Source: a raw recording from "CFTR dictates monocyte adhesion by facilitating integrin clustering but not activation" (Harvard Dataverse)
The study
The authors ask how CFTR, the channel mutated in cystic fibrosis, affects monocyte adhesion and the integrins involved. Flow-chamber assays were recorded on three days, with or without the chemokine CCL2 and with 0, 10 or 50 µM CFTR inhibitor.

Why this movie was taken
It is one field of many in that comparison, here with 10 µM inhibitor (compound and timing not recorded) and no CCL2 (inferred from the folder label). 'Adherence' names the assay, not what each cell does. The paper describes a chamber coated with P-selectin and ICAM-1. The monocytes' source is not recorded for this assay. Greyscale is transmitted light with DIC-like relief; nothing is fluorescently labelled, so integrins cannot be seen. Dark bands at top and bottom appear to be channel walls. Flow is inferred to run right to left; shear stress and time since perfusion began are unknown. There are 30 raw frames, 0.1 s apart (inferred rate), 0 to 2.9 s, about 0.97 µm per pixel (inferred), with fixed contrast and no registration or shading correction. Cell density differs between fields, and the short span limits judging slow movement or lasting attachment.

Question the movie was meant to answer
How do monocytes given this inhibitor dose without CCL2 behave on the coated surface under flow?

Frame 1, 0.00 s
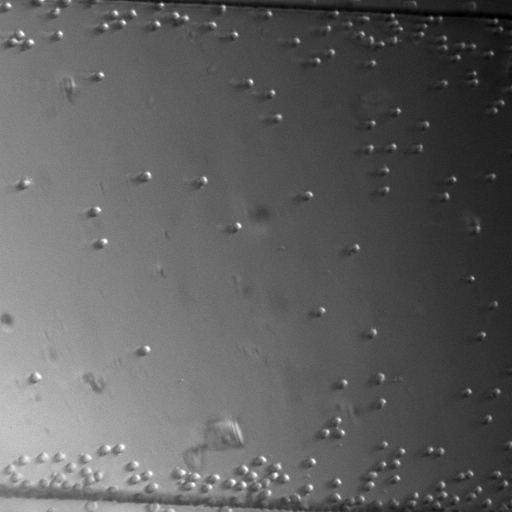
Monocytes in this chamber face a stripped-down version of an inflamed vessel wall. P-selectin on the floor can catch PSGL-1 on a passing cell through bonds that form and break quickly, letting it tether and roll. ICAM-1 is the ligand for the β2 integrins LFA-1 and Mac-1, which hold a cell against shear once they shift to higher-affinity, clustered states. CCL2, acting through CCR2, normally helps trigger that shift; without it, selectin tethering and whatever integrin activity the cells already have must do the work. The experiment asks whether partly blocking CFTR alters that balance, perhaps through ion or membrane signalling upstream of integrins.

At this moment the monocytes are compact and round, with no obvious spreading or flattened leading edge, so none shows the shape expected after prolonged firm adhesion. They crowd along both side walls and are sparse mid-channel, probably because flow slows near the walls, though uneven loading or settling could do the same. Most mid-channel cells are single; a few touch, including a trio, which could be cell-to-cell capture or chance. Many share a similar sharp focus, suggesting they lie near the floor, but one frame cannot separate arrested cells from rolling or drifting ones.

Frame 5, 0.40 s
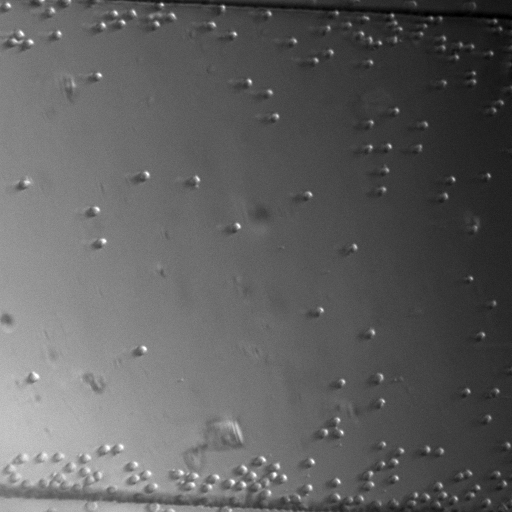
Many monocytes are creeping downstream while close neighbours stay still, which fits tethering and rolling on the floor, with adhesion varying from cell to cell. Over 0.4 s most mid-channel cells advance only about 1–4 µm, well under one cell diameter and typically near 3 µm/s. Two others do not shift at all, so stage drift cannot explain the motion. Free cells would probably pass much faster, although the flow rate is unknown, so these cells are probably being braked by P-selectin–PSGL-1 bonds breaking at the rear as new ones form in front.

One left-central monocyte shows this unevenness clearly: it blurs and jumps about 6 µm within 0.2 s, then almost stops, and its surface relief changes as if it turned. Probably a load-bearing bond failed and new ones caught it. Beside the upper side wall a touching pair gives way between 0.2 and 0.3 s: the upstream cell slips about 11 µm and stops again, while its partner is still sliding, smeared, at 0.4 s. The still cells may be held by β2 integrins on ICAM-1 or merely pausing between bond failures; 0.4 s cannot tell. All remain round, and CFTR's role cannot be judged from this field alone.

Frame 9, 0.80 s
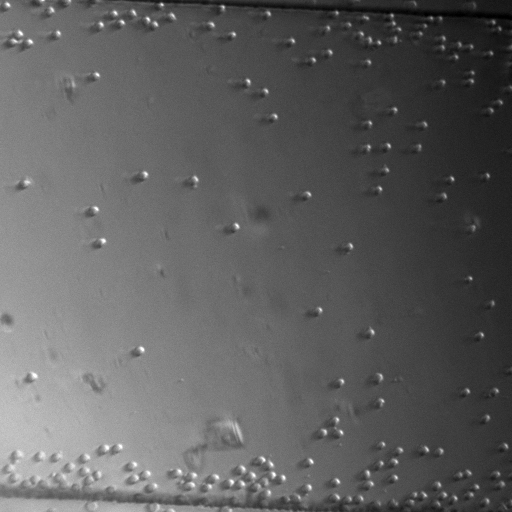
Monocytes on the floor stay strongly braked, and this interval supplies the comparison that was missing. A faint, out-of-focus streak sweeps downstream across mid-channel between about 0.5 and 0.7 s, covering roughly 200 µm in 0.1 s, or some 2 mm/s. It is probably an unbound cell carried in faster fluid above the surface. That confirms the right-to-left flow and supports the tethering reading, although fluid next to the floor is slower, so the braking cannot be calculated from it.

The floor cells still differ from one another. Several mid-channel monocytes advance 2–4 µm, while others, including the touching trio, move 1 µm or less. The partner of the pair by the upper wall stops by 0.5 s, some 25 µm from where it let go, so a slipping cell can be recaptured within a few tenths of a second. Among the crowd by the lower wall, a monocyte moves about 6 µm, mostly in the last 0.1 s, and closes on an almost stationary neighbour. Such differences probably reflect how many selectin bonds each cell holds, perhaps with integrin–ICAM-1 bonds in the slowest. All remain round; firm arrest is still unproven.

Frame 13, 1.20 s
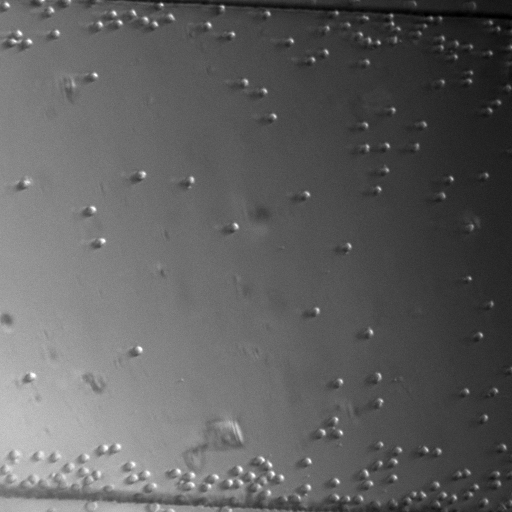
Two modes of braked movement now show up among neighbouring monocytes. One left-central cell slides downstream almost evenly, covering about 4 µm in 0.4 s, as expected if many short-lived selectin bonds share the load and break a few at a time. By contrast, a monocyte in the upstream group creeps only about 1 µm until 1.0 s, then slips some 2 µm and slightly sideways within 0.1 s before nearly stopping again. Probably a few load-bearing P-selectin–PSGL-1 bonds failed together and the cell pivoted onto new ones.

Close by, another cell stays in place, and the small bump on its upper edge keeps its orientation, so it is neither travelling nor visibly turning. Integrin–ICAM-1 bonds could be holding it, but a longer selectin pause would look the same. Most other mid-channel cells creep 0.5–3 µm, and none visibly detaches or spreads, so slow, uneven rolling still dominates.

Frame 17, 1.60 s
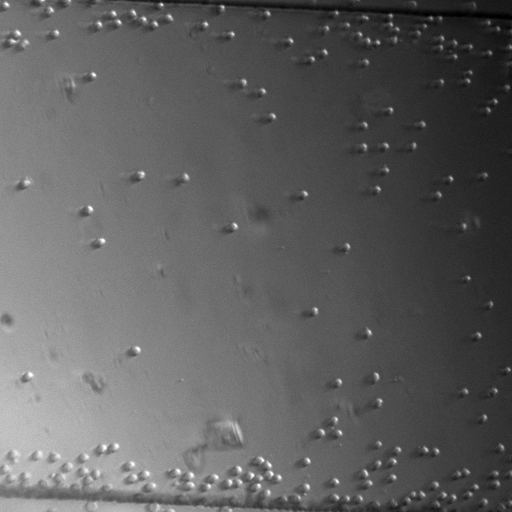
Monocytes keep rolling unevenly, and one now shows how the load may shift between bonds. In the left-central group, a monocyte travels about 5–6 µm in 0.4 s and drifts some 2–3 µm sideways, while the bump on its lower edge disappears. It is probably rotating as tethers release and re-form off its midline. A nearby cell slides about 3 µm more evenly, yet the monocyte just beside that one moves only about 0.4 µm, so local flow alone is unlikely to explain their difference; bond number or integrin engagement probably varies from cell to cell.

Upstream, another monocyte creeps about 2 µm and then slips some 4–5 µm in the last 0.1 s, away from a fixed floor mark, consistent with a failed tether. The bump-bearing cell noted earlier remains exactly in place with its bump in the same orientation, whereas the trio's members still creep by a little under 1 µm. Longer holding makes integrin–ICAM-1 support more plausible for the bump-bearing cell, but a selectin pause remains possible. No floor cell visibly spreads.

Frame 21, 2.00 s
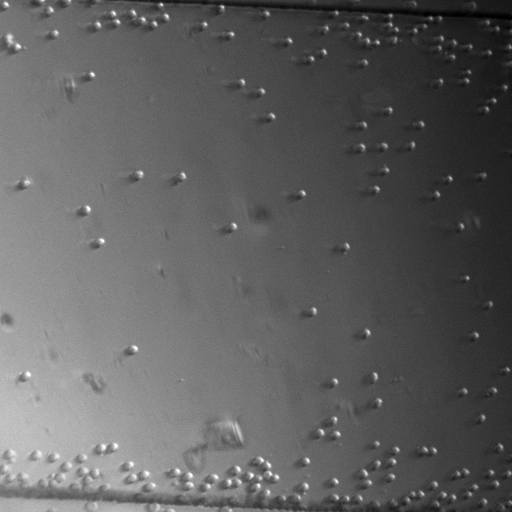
Monocytes are still rolling slowly and unevenly, and the touching trio is plainly not held. Its upstream lower member slips about 2 µm and closes on its neighbours, which creep about 0.6 µm. That weakens the case for integrin–ICAM-1 arrest in this cell: slow creep on selectin bonds with an occasional loss now explains it better. Just above the trio, a monocyte creeps about 1 µm until 1.8 s, then moves nearly 3 µm by 2.0 s, repeating the pause-and-slip pattern.

At the downstream edge near the other side wall, a cluster of three monocytes shifts about 7 µm and rearranges until two partly overlap. Its trailing member draws out a pointed rear at 1.7–1.8 s, and from 1.9 s a small speck stays fixed on the floor behind it as the cell moves on. This is probably the anchor of a membrane tether, or a shed piece of one; rolling neutrophils on P-selectin pull such rear tethers, which bear load (PMC4928115). Debris uncovered by the cell is the alternative.

The bump-bearing cell and one near the downstream edge have not moved at all, so they are the best candidates for integrin-supported holding, though neither spreads. A central monocyte creeps under 1 µm but steadily.

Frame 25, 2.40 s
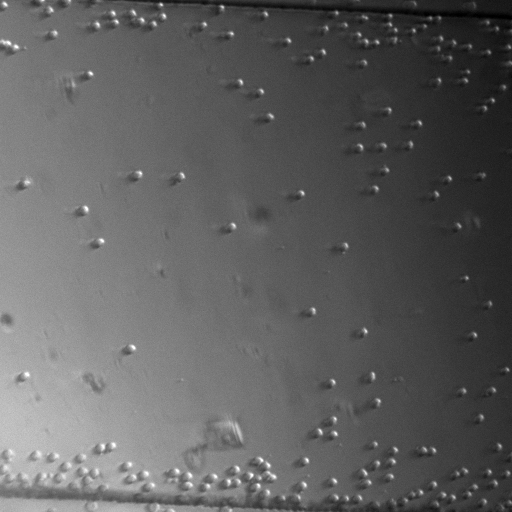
Rolling monocytes pass a slightly quieter 0.4 s: most mid-channel cells creep 0.6–2.5 µm, without the 5–7 µm advances seen earlier, although the typical cell covers the same 1.2 µm as before. The lack of large slips is probably chance variation in selectin bond failure, and it is not evidence that integrins are engaging progressively. One upstream monocyte still advances nearly 3 µm, while close neighbours move 1 µm or less, so braking remains uneven. The trio's upstream lower member creeps another 2.5 µm, mostly after 2.1 s, as the upper member moves only 0.4 µm, again favouring selectin-braked rolling over firm arrest for that cell.

The downstream cluster by the side wall keeps rearranging: its leading cells swing toward mid-channel and advance several micrometres to the edge of view, leaving the three nearly in a row along the flow. Drag could produce this if the trailing cell is the better anchored and the cells adhere to one another; the speck still fixed on the floor behind that cell fits a rear tether.

The bump-bearing cell keeps its place and bump orientation, and the cell near the downstream edge is also still. The central monocyte creeps another 0.9 µm, so it looks like a slow roller. Integrin support remains possible for the two still cells, but neither spreads.

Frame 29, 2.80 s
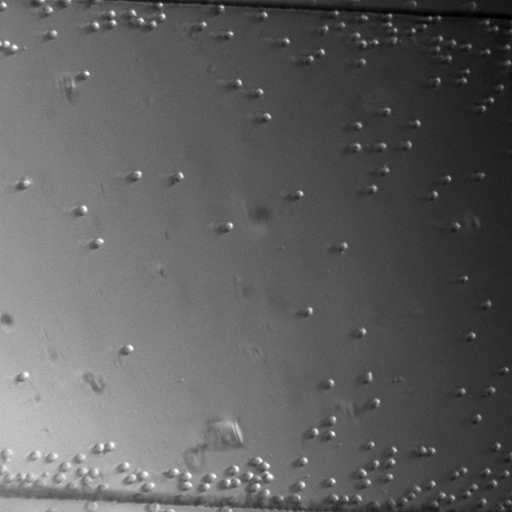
Monocytes in the trio are now separating, which suggests each is held mainly by its own floor bonds. The downstream lower member creeps slowly until about 2.5 s, then covers some 3 µm over the next 0.2 s. Its lower neighbour follows by about 2.4 µm, while the upper one moves only 0.7 µm. The gap widens without the leader visibly dragging the others along, so any cell-to-cell bonds here are probably weak or absent. The leader had already crept about 6.5 µm by 2.4 s, so its acceleration is a slip in a rolling cell rather than the release of an arrested one.

Elsewhere rolling continues at similar speeds: several mid-channel monocytes creep 2.5–3.5 µm, among them the central cell that had looked nearly held, and one just upstream of the trio. The bump-bearing cell and the one near the downstream edge do not move. Some monocytes thus hold throughout the interval beside rolling ones, but without spreading or a longer record, integrin–ICAM-1 arrest remains unproven, and CFTR's contribution needs the comparison fields.

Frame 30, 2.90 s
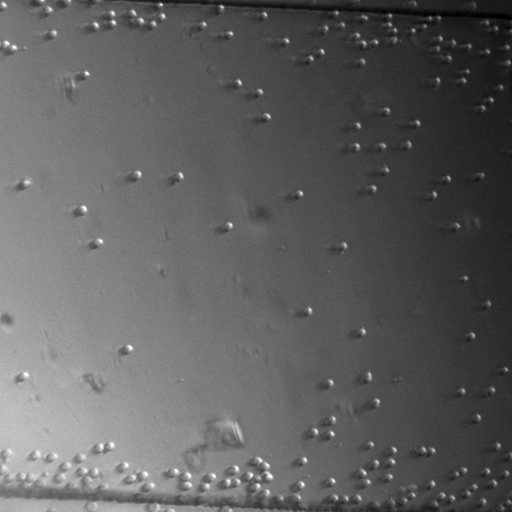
Monocytes end the recording as they began it, braked on the floor and moving unevenly. In this last 0.1 s most mid-channel cells creep about 0.3 µm, and even the fastest, in the upstream group, covers only about 1 µm. Beside the lower side wall, a monocyte in the upstream crowd blurs and appears to jump downstream by about a cell diameter, leaving its neighbours nearly in place. Its selectin tethers probably failed together, but the recording stops before showing whether it was recaptured or released.

The bump-bearing cell has now kept its position and bump orientation throughout, as has a cell near the downstream edge, so these two remain the best candidates for β2 integrin–ICAM-1 support. The trio's members, by contrast, have each crept 5–11 µm. Overall, this field shows slow, stepwise rolling alongside a little holding without CCL2, and no visible spreading. It cannot separate the CFTR inhibitor's effect from ordinary variation between cells.

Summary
P-selectin on the chamber floor probably brakes each monocyte through short-lived PSGL-1 bonds, while β2 integrins on ICAM-1 could hold it longer. From 0 to 2.9 s, most mid-channel monocytes move 5–17 µm downstream, typically about 11 µm or 3.7 µm/s, and the fastest moves about 24 µm. An out-of-focus streak at 0.5–0.7 s, probably a free cell higher in the flow, moves at about 2 mm/s, hundreds of times faster. Some cells creep evenly; others pause and slip, as expected if bonds sometimes fail together. The largest slip followed is beside the upper wall, where one cell of a pair runs about 25 µm between 0.2 and 0.5 s and stops again.

The trio creeps throughout, by 5–11 µm per cell, and the central monocyte by about 8 µm, so all are slow rollers. Only the bump-bearing cell and one cell near the downstream edge stay put mid-channel; a few along the upper wall also hardly move. No cell visibly spreads, and rolling does not slow: the typical cell covers the same distance in each half of the movie.

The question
Partly answered. With inhibitor and without CCL2, most mid-channel monocytes roll slowly and unevenly rather than arrest. The 0.00, 0.80, 1.60, 2.40 and 2.90 s frames show this together: nearly all mid-channel cells advance steadily, while two stay within about 0.2 µm. Slips appear throughout, clearest at 0.1–0.5, 1.0–1.1 and 1.5–2.0 s; a cell by the lower wall appears to jump at 2.9 s. The two still cells may be firmly held, but 2.9 s cannot establish lasting arrest. The bonds themselves are invisible, so selectin and integrin roles are inferred. Comparison fields show no simple dose effect on rolling: moving cells typically cover about 6 and 10 µm in two fields without inhibitor, 11 µm in a second 10 µM field and 7 µm in one 50 µM field, all without CCL2. The crowded fields are the slow ones at either dose, so density or local flow could explain the spread. CFTR's effect needs more fields, longer records and the CCL2 arms.

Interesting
1. Two mid-channel monocytes stay still while tracked neighbours creep about 5 µm or more. They may form a separate, integrin-held state, or be damaged or stuck nonspecifically. The difference is clear; the cause is uncertain. In neutrophils on P-selectin, integrins near bound PSGL-1 can activate in under a second (PMC9692129), so holding without chemokine is possible. Test with β2-blocking antibody, EDTA, a viability dye and minutes-long recording.

2. Some rolling monocytes step sideways as they slip, by up to about 3 µm and in opposite directions in different cells, and their surface relief changes. Tethers may sit unevenly, perhaps on microvillus clusters, so the cell pivots when one fails. Moderately sure of the motion, which exceeds the channel's tilt; unsure of the mechanism. Test with fast footprint (TIRF) imaging of labelled PSGL-1, and by varying P-selectin density.

3. Touching monocytes behave differently: the trio loosens as its leader moves ahead, while the downstream cluster swings into a row by 2.4 s. The cluster's trailing cell draws out a pointed rear and leaves a speck fixed on the floor from 1.9 s, perhaps a membrane-tether anchor like those of rolling neutrophils (PMC4928115), or uncovered debris. That cell may anchor its partners, or floor bonds and local flow may explain both groups. Low confidence. Test with a membrane dye, lower cell density, and PSGL-1 or L-selectin blockade.

